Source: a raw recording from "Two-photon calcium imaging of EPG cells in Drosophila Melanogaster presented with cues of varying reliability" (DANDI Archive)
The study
The authors image EPG neurons, the head-direction (compass) cells of the Drosophila central complex, in head-fixed flies walking on an air-supported ball with visual and/or wind cues. They ask how cue reliability shapes the head-direction signal, and how cues are combined and learned.

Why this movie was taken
It is one of many recordings, not chosen for what it shows. An adult female (fly 62, 60D05/GCaMP7f) sees a bright stripe rotating in open loop, regardless of her turns; its speed, direction and position are not in the file. The protocerebral bridge runs across the frame; each half maps the full circle of directions. GCaMP7f brightens with calcium. Top: fluorescence. Bottom: rise above each pixel's 20th percentile in the clip, smoothed more; leftover brain movement also shows there. Frames average 2 volumes and 12 planes, so depth is lost; 138 frames, about 0.22 s apart, 0 to 29.88 s. Rigid in-plane motion correction (up to 6.3 raw px), no bleaching correction; the view may be mirrored. No scale. Recorded cumulative heading goes from 0 to -257 degrees at 14 s, then to -42 at 27 s.

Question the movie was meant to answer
Where in the bridge is EPG calcium high while the stripe rotates, and does this change over time?

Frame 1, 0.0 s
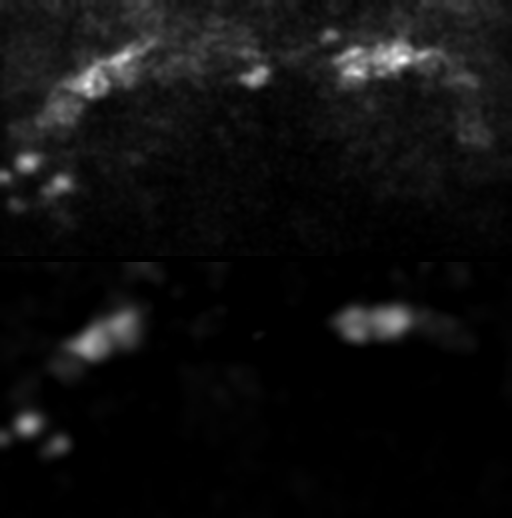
EPG neurons are the fly's compass cells. From other work, each EPG arborises in one wedge of the ring-shaped ellipsoid body and sends its axon to one glomerulus of the protocerebral bridge [PMC9477501]. Local excitation, including loops through PEN and PEG neurons, and broad inhibition, including via Delta7 neurons, sustain one activity bump on the ring. The bridge carries that bump twice, once per half, and when heading changes both copies shift in the same direction along the bridge, like windscreen wipers [PMC5440168]. Turning signals move the bump through PEN neurons, while ring neurons carry visual input that can anchor it. Here the stripe ignores the fly's turns, so self-motion and vision can disagree, and the bump may follow either, or a compromise.

At the start the compass holds one coherent direction. GCaMP7f reports high calcium in one compact group of about two neighbouring glomeruli per half: in the inner-to-middle part of one (the first half in these notes) and in the outer-to-middle part of the other (the second half). These probably represent the same heading. Round spots below the second half's lateral end are probably EPG cell bodies; they also rise above baseline, but a depth shift could do this as well as calcium. The spot near the midline is bright in raw fluorescence but barely above its own baseline, so it says little about heading.

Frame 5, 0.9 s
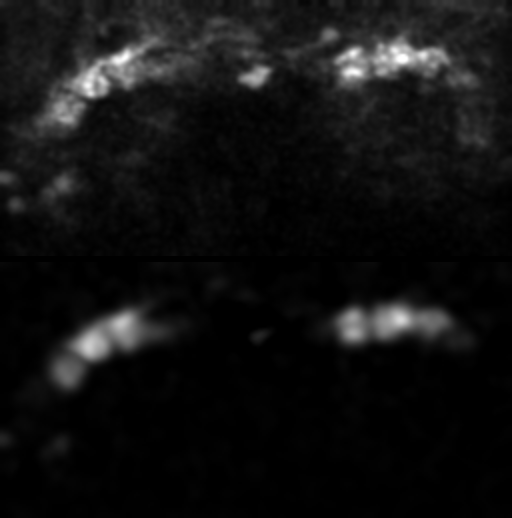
The compass bump widens more than it moves. In each half, the two EPG glomeruli that were already active stay bright, while their lateral neighbour gains calcium over several successive frames. The half that was active further out also recruits a faint medial neighbour by the end. A heading change should carry both copies the same way along the bridge, but here the main growth is outward, in opposite directions, so it does not yet show a coherent turn. Probably the total EPG drive rises, or self-motion and stripe signals pull on different flanks and broaden the bump before one prevails. GCaMP7f's lag could also keep the older glomeruli bright early in a shift.

The round spots below the lateral end dim within a single frame step, the brightest almost completely even in raw fluorescence. That is faster than somatic calcium usually clears, so they probably left the imaged depth as the brain moved.

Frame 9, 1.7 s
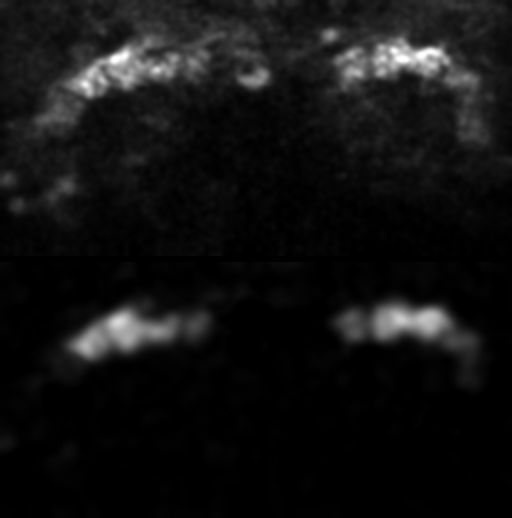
The compass bump is now moving: both copies travel the same way along the bridge, as expected when the represented heading changes. In one half, the outermost active EPG glomerulus loses its calcium over about 0.6 s while the medial neighbours fill in one after the other. In the other half, the innermost active glomerulus dims, its lateral neighbour brightens to match the peak, and EPGs nearer the lateral end join late and faintly. The peaks advance by roughly one glomerulus or less, about 45 degrees at most if each half maps the full circle over eight glomeruli.

Probably PEN input excites EPGs ahead of the bump, or stripe-driven ring neurons release them from inhibition, while Delta7 and ring inhibition silence the trailing side. Without the stripe's trajectory, this movement alone cannot separate the two. The earlier opposite-direction widening was brief: the lateral recruit that has now faded was not a leading edge, whereas its counterpart in the other half was.

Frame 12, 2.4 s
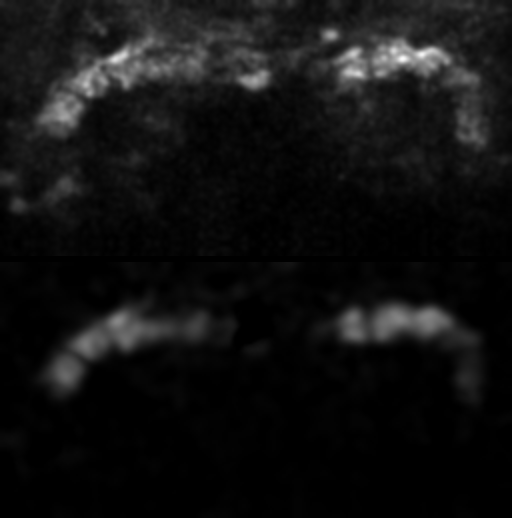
The compass has stopped advancing and is spreading back toward the side it had just left, as its overall activity weakens. In one half, the EPG glomerulus near the lateral end, probably the one that fell silent earlier, regains calcium steadily, while the former peak and its neighbours dim. In the other half, the innermost active glomerulus recovers to nearly match its two slightly dimmed lateral neighbours. These gains point the same way along the bridge, opposite to the last shift, so they fit one heading signal being pulled back. It is not yet a clean return: the old peaks persist, and weak activity remains on the other flank.

The result is a lower, flatter bump over about four or five glomeruli per half. Probably new drive, from turning or the stripe, excites the re-recruited flank while inhibition limits the total. Reduced walking drive or conflicting cues could also lower the peak. GCaMP7f's slow decay would exaggerate the width, but brain movement alone poorly explains neighbouring glomeruli changing in opposite directions.

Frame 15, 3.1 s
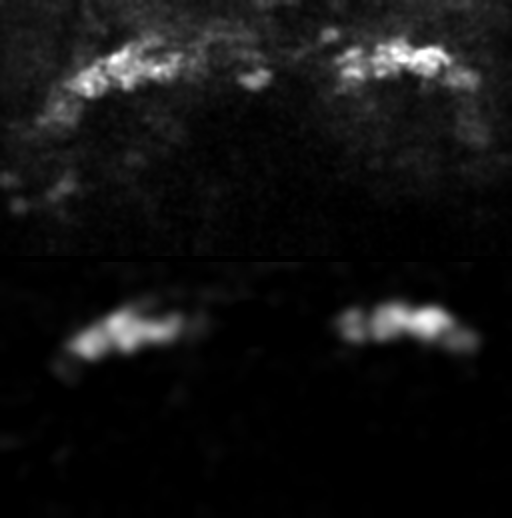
The compass bump sharpens again, then resumes moving the way it went at 1.7 s. Within one frame step, EPGs on both flanks begin losing calcium while the core brightens: in one half the lateral-end glomerulus and the most medial recruits fade, and in the other the weak lateral-end signal disappears. Over the next two steps the peak shifts by less than a glomerulus. In the half that lost its lateral-end activity from a strong level, the second half, calcium strengthens medially; in the first half, the innermost glomerulus dims while its lateral neighbours gain, including one beyond the peak.

Opposing changes in flank and core fit recurrent excitation strengthening the favoured EPGs while Delta7 and ring-neuron inhibition suppress the rest. Probably PEN turning input or the stripe then biases which side wins; this movie cannot say which. A return of walking drive could also raise the peak. The apparent pullback at 2.4 s did not last, so it was more likely a transient broadening than a real return of heading.

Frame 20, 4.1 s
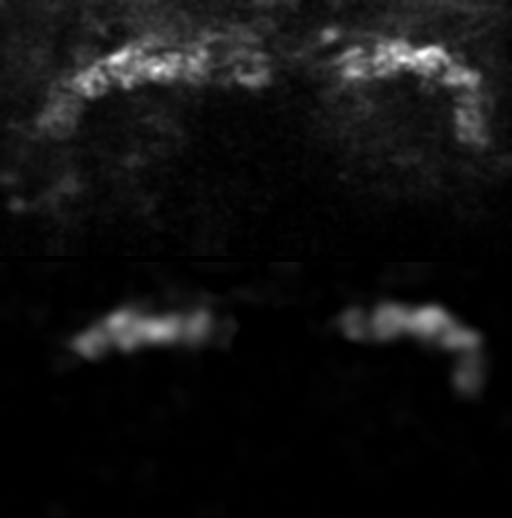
The compass keeps turning the same way, with new EPGs joining at the leading edge faster than the trailing ones fall silent. In the second half, calcium fills medially step by step, the peak passes to the next medial glomerulus, and the lateral flank dims. In the first half, EPGs toward the lateral end brighten in order, with the outermost rising steadily from about 3.5 s. Both copies together move by about 30 degrees of the ring, which supports the resumed shift noted at 3.1 s.

The former peak dims late, after about 3.7 s, leaving a flatter bump over roughly five glomeruli per half. Probably PEN turning input or the stripe excites the leading side while inhibition divides a limited drive among more EPGs. GCaMP7f's decay would leave a trailing tail, but the innermost active glomerulus in the first half dims and then slightly recovers at 4.1 s; if real, that needs renewed drive, perhaps from conflicting cues.

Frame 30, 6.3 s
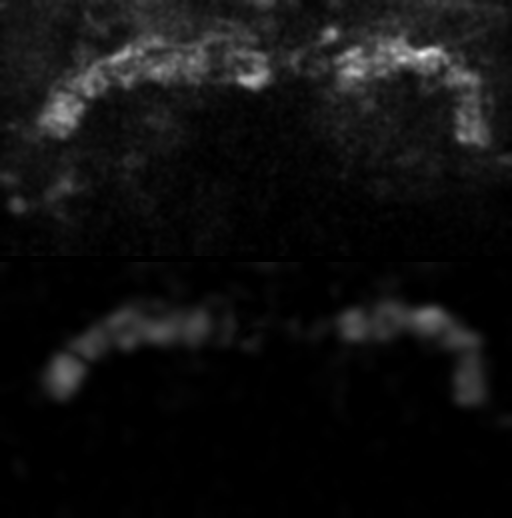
The compass first swings back, then loses its sharp preference. From 4.1 to 5.2 s one half recruits its lateral-end EPG glomerulus while its medial flank fades; in the other, the innermost glomerulus strengthens while the lateral end falls. Both halves thus undo part of the earlier shift, so the slight recovery at 4.1 s was probably real. The main peaks persist, however, so the flanks move more than the bump's centre. By 5.9 s the flanks begin reversing again.

The core then dims in both halves over two frame steps, at 6.1 and 6.3 s. The forward flank and one lateral end gain calcium first, and by 6.3 s the lateral end of the other half has brightened too, leaving weak activity across most of the circle. From known wiring, the two lateral ends represent nearly adjacent directions, far from this core. A bump may therefore be forming there, perhaps drawn by the stripe, or falling drive may be weakening the ring's winner-take-all competition. The midline spot brightens only slightly and the cell bodies hardly change, so a depth shift is not the obvious cause.

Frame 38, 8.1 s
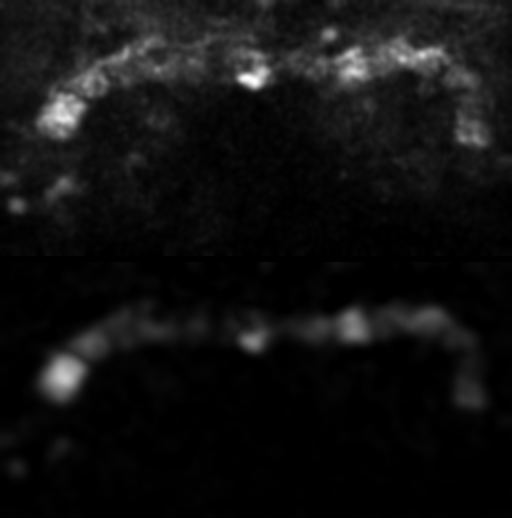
The compass regains a preferred direction, now displaced opposite to its earlier main advance. In one half, EPG calcium drains from the medial and middle glomeruli while the outer pair brightens. By about 7.9 s the inner member of that pair fades too, leaving the lateral end as a strong peak. In the other half, the inner glomerulus strengthens by 7.0 s and its medial neighbour slowly follows, while the outer peak dims but persists. In known wiring, a lateral-end EPG on one side lies between the two most medial EPGs of the other on the ring, so this pairing fits one heading.

The loss of preference at 6.3 s was therefore probably a transition between bump positions: drive from turning or the stripe favoured new EPGs, and inhibition then suppressed most of the old ones. The remaining outer peak suggests incomplete competition.

The spot near the midline now rises steadily and could be a medial glomerulus where the bump wraps around, as could the other lateral end's late, weak recovery. Cell-body spots brighten slightly too, so a depth shift may contribute.

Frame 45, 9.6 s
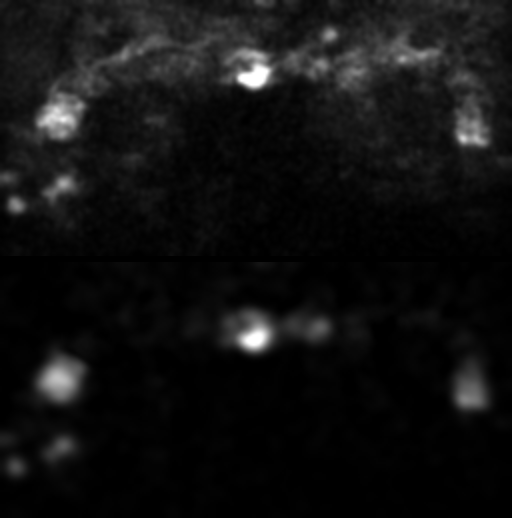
The compass bump carries on in the direction noted at 8.1 s, opposite to its early advance, and now crosses the point where the bridge's map wraps round. The second half's lateral-end EPG glomerulus strengthens until about 8.7–9.2 s, then dims as the midline glomerulus keeps rising. In the first half, the old outer peak fades and flickers, activity passes from the inner glomerulus to its medial neighbour, and the lateral end brightens abruptly from 9.4 s. In the same step the second half's most medial EPGs, beside the midline, gain calcium, as the matching copy of that leading edge should.

From known wiring, both lateral ends and the most medial EPGs lie side by side on the ring. These scattered patches therefore fit one compact bump, supporting 6.3 s as an early sign of this position and the midline spot as EPG signal. Probably PEN input or the stripe drives the leading side while inhibition clears the rest, ending the incomplete competition of 8.1 s. The sharp final loss in the middle may include a depth shift, but that poorly explains simultaneous gains at the leading edges.

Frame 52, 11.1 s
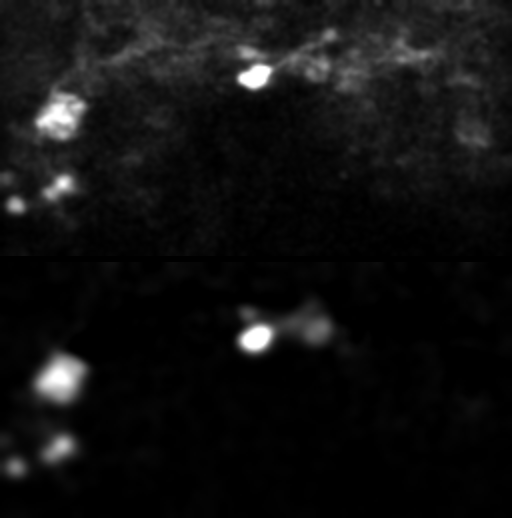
The compass bump stops at the wrap point, slips back slightly and settles into a sharp peak. In the first half, the lateral-end EPG glomerulus, which had just joined as the leading edge, begins to fade at 10.0 s, loses most of its calcium by 10.5 s and is close to baseline by 11.1 s. The second half's most medial activity, beside the midline, clears over the same period. The second half's lateral end meanwhile brightens steadily, the midline glomerulus stays intensely active, and the first half's inner glomeruli remain weakly active behind the bump. Losing the front in both copies moves the bump's centre back by roughly half a glomerulus, so the advance past the wrap point did not hold.

From known wiring, the midline and lateral-end signals are probably copies of one direction. The coordinated loss fits Delta7 and ring inhibition silencing that flank, while recurrent excitation strengthens the favoured EPGs. GCaMP7f decay probably prolongs the fading tail. After 10.5 s the peaks barely move, so turning and stripe drive may be weak or balanced.

Cell bodies below the active lateral end brighten gradually alongside it, suggesting somatic calcium in EPGs, though a depth shift remains possible.

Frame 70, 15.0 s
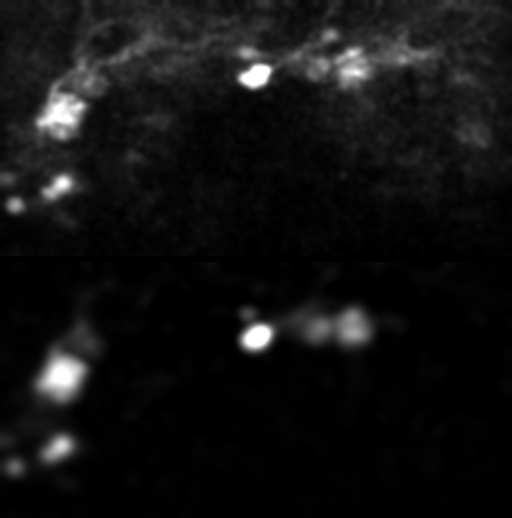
The compass holds its heading but probes repeatedly in the direction of its slight return at 10–11 s, away from the wrap point. The midline EPG signal and the second half's lateral end stay strongly active throughout, so the bump's core barely moves, although display saturation at the midline could hide small changes there. On the probing flank, the first half adds the next glomerulus outward from about 11.6 s, and by 12.2–12.4 s the second half faintly adds the medial neighbour of its lateral end. Both gains point the same way along the bridge. The two recruits weaken together by 13.1 s, return at 13.5 s, weaken again around 14.0–14.4 s and strengthen once more by 15.0 s.

These paired pulses, roughly 1.2–1.5 s apart, suggest that input arrives repeatedly at one flank while recurrent excitation and inhibition hold the core. The fly's recorded turning reverses around 14 s, yet similar pulses occur before and after it, so they do not simply follow net turning. Momentary turns between the one-second heading samples, or the unrecorded stripe, could still drive them.

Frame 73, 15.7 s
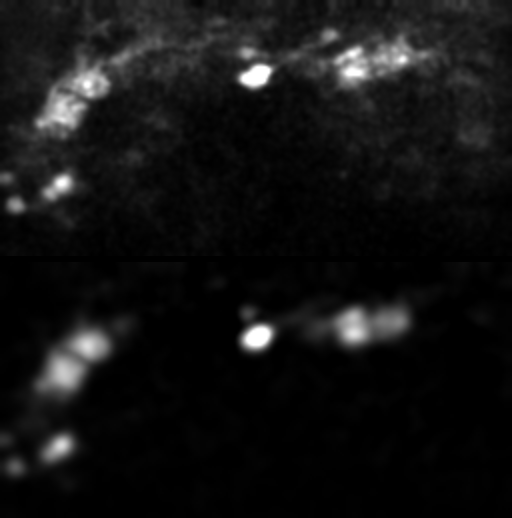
The compass stops probing and makes a real step along the flank it had been testing, which is the direction of its first advance at 1.7–4.1 s. Almost nothing changes until 15.3 s. In the second half, the glomerulus medial to the lateral end then gains calcium at 15.5 s and reaches the brightness of its neighbour by 15.7 s, as the lateral end dims. In the first half, the next EPG glomerulus outward brightens while the innermost one fades. The peaks shift by one glomerulus or less, mostly in a single frame step.

Loss behind and gain ahead in both copies fit PEN or stripe drive tipping the leading flank past threshold, with Delta7 and ring inhibition silencing the trailing side. Cell bodies barely change, so a depth shift is unlikely. The midline signal stays bright, but saturation could hide a decline, as could slow GCaMP7f decay.

The step comes about a second after the fly's net turning reversed. Which way a turn should move the bump in this view is not known, and the stripe's path is missing, so the timing favours neither self-motion nor vision.

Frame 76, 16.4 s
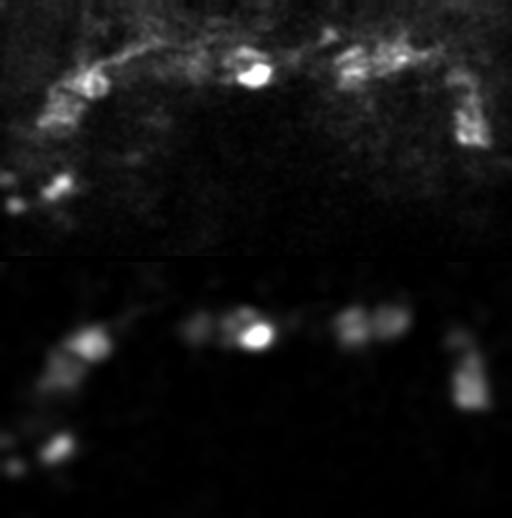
The compass stops advancing and begins building a competing peak almost across the ring. The first half's lateral-end EPGs, silent at 15.7 s, gain calcium steadily from 15.9 s and involve their medial neighbour. The second half's most medial EPGs rise with them, mainly from 16.1 s. These two places lit up together at 9.4–10 s, when the bump briefly reached past the wrap point, so both copies of the map agree and the rise is probably real neural activity; nearly stable cell bodies also argue against a depth shift.

The existing bump weakens rather than slides. The second half's lateral end, which should lie between old and new positions on the ring by way of the wrap point, dims, while its medial neighbour persists. The first half's leading pair also loses calcium, more from its inner member. The glomeruli on the other way round stay largely silent too. This looks more like a jump starting than a smooth movement: new drive probably ignites distant EPGs while shared inhibition lowers the old peak. Stripe motion or the fly's reversed turning could supply it.

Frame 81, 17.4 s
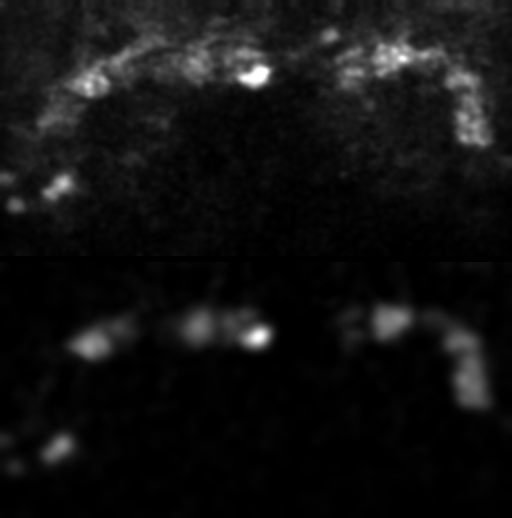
The compass carries two peaks that lean toward each other across the part of the ring between them. Most of the change comes after 17.0 s. On one side of the old bump, the second half's lateral-end EPGs flicker, then fall to near baseline, the first half's inner glomerulus fades and the midline signal weakens slightly. On its other side, the first half's next glomerulus outward brightens, and the second half faintly recruits one further toward the midline, so the old bump edges forward even as it weakens.

The competing peak extends the opposite way: the medial neighbours of the first half's lateral end join, and the matching medial EPGs of the second half strengthen. Both copies thus add activity at both borders of the same gap, though its middle stays quiet. The new peak lies nearly opposite the old one on the ring, so it need not mean a return to an earlier heading.

Probably drive now favours headings in or beyond the gap, local excitation recruits the borders, and inhibition clears the old bump's far flank. Cell bodies dim slightly, but a depth shift poorly explains these paired opposing changes.

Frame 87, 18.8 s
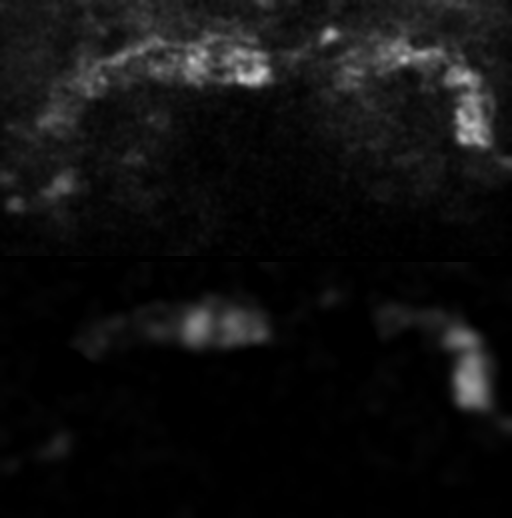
The compass resolves its two-peak conflict: the newer peak wins and the older bump dies out. In the second half, the outer EPG glomerulus loses calcium steadily and is barely above baseline by 18.8 s, while the medial pair strengthens. In the first half, the middle glomerulus fades as the lateral-end group holds, then brightens. Both copies therefore transfer to the same heading, probably through shared Delta7 and ring inhibition letting the better-supported peak silence the other.

EPGs between the peaks gain only weakly, around 18.3–18.5 s, and never become the maximum. The transfer therefore looks like a jump with some bridging activity, not a bump sliding through the gap. The stripe or self-motion could have favoured the new site; nothing recorded here separates them.

The midline EPG signal and the cell bodies dim over the same second or so, as expected if they belonged mainly to the old bump; a depth shift may contribute, but poorly explains the medial gains.

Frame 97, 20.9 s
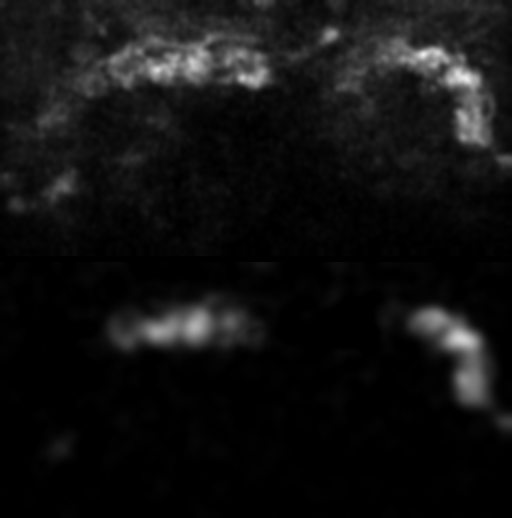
The compass holds the newly won heading only until about 19.4 s, then slides by roughly one glomerulus. First the leftover activity clears, leaving calcium in the second half's medial EPGs and the first half's lateral end, while the midline glomerulus partly recovers. At 19.8 s this sharp bump flattens and EPGs brighten across most of the bridge, including the second half's outer glomerulus, where the old peak had been. That outer signal drains by 20.5 s as a single peak rebuilds between the two sites: the second half's innermost EPGs dim while those further outward brighten, and the first half's peak passes medially from the lateral end.

Both copies therefore move together, by about 40 degrees of the ring and opposite to the first advance, so the jump's landing point was not final. Probably a renewed input briefly revived the old headings, then local excitation and shared inhibition settled on an intermediate one. PEN turning input or the stripe could have done this; the turn direction cannot decide, because the sign linking turns to this view of the bridge is unknown. A depth shift may add to the brief broadening, but poorly explains the lasting displacement.

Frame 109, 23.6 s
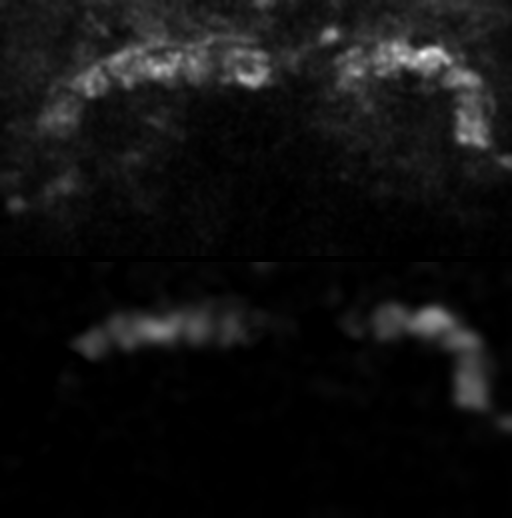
The compass mostly holds the intermediate heading, at lower amplitude, then steps further back in the direction it was sliding at 20.9 s. From 21.4 to 23.1 s the same EPGs stay active in both halves. The first half's balance wavers between its lateral end and more medial EPGs, and a faint medial recruit at 22.7 s is lost by 23.1 s. By 23.6 s that recruit returns more strongly, the peak passes to its lateral neighbour and the lateral end dims. The second half matches this: its peak moves one glomerulus outward and another joins toward the lateral end.

Loss behind and gain ahead in both copies argue against a depth shift as the main cause. Probably PEN or stripe drive had been too weak to move the bump until the leading flank won. The fly's recorded heading barely changes between 21 and 23 s, as the bump holds, so weak turning input is one reason for the pause; the stripe remains another possible influence. The bump is broad, over about five glomeruli per half, and its trailing side persists, so inhibition has not yet cleared the old heading; GCaMP7f decay may exaggerate this.

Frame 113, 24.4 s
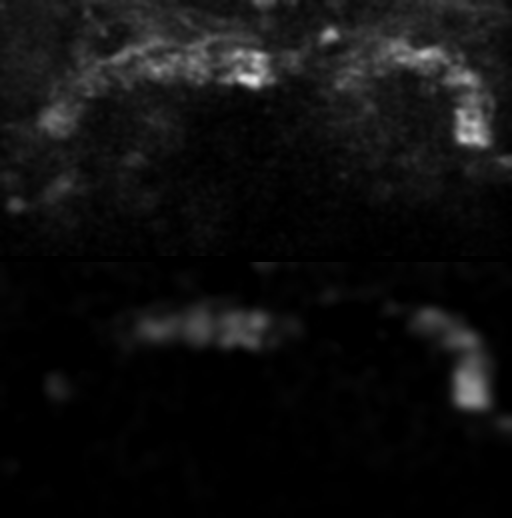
The compass abandons the backward step of 23.6 s and returns toward the heading marked by the first half's lateral end and the second half's medial EPGs. Little changes until 23.8 s. By 24.0 s both trailing flanks are losing calcium, and the first half's lateral end has become its peak. By 24.2 s the first half's medial recruits are nearly silent, as are the second half's outermost active EPGs. The second half's medial glomerulus strengthens through 24.4 s as its former peak dims.

Both copies thus move together by one to two glomeruli, so a depth shift is an unlikely main cause. Probably PEN or stripe drive reignited EPGs that were still partly active, and shared inhibition cleared the extended flank. The 23.6 s step was therefore a short-lived excursion. With heading sampled once a second and no stripe record, so quick a reversal cannot be assigned to turning or vision. The second half's lateral end rises faintly, perhaps a leading edge across the wrap, but it also flickered earlier.

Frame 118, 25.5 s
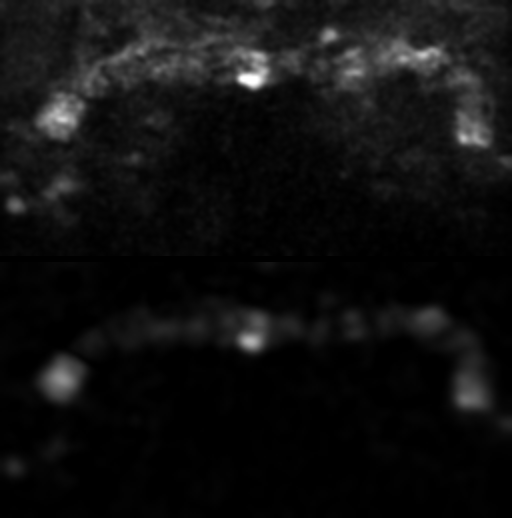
The compass carries the 24.4 s return on across the map's wrap point, so the second half's faint lateral-end rise was a leading edge. EPGs there brighten steadily from 24.6 s, and the midline glomerulus strengthens alongside. The first half's lateral end, now trailing, falls to roughly half its previous level by 25.1 s, and the second half's medial and middle glomeruli fade gradually. The second half's lateral end with the midline marked one heading at 10–15 s.

The handover is incomplete. The first half's middle glomerulus persists and its inner one rises faintly from 25.1 s, leaving weak calcium across most of the bridge. Probably recurrent excitation builds the new peak before shared inhibition clears the old one, with GCaMP7f decay adding a tail. Cell bodies below the rising lateral end brighten slightly, but a depth shift poorly explains the paired gains and losses.

The bump crossed this point in the opposite direction at 9–10 s: then the second half's lateral end led and the first half's followed, and now the order is reversed. The fly's net turning also differs in sign between the two periods, so self-motion could account for both crossings, but the stripe's path is unknown and could do the same.

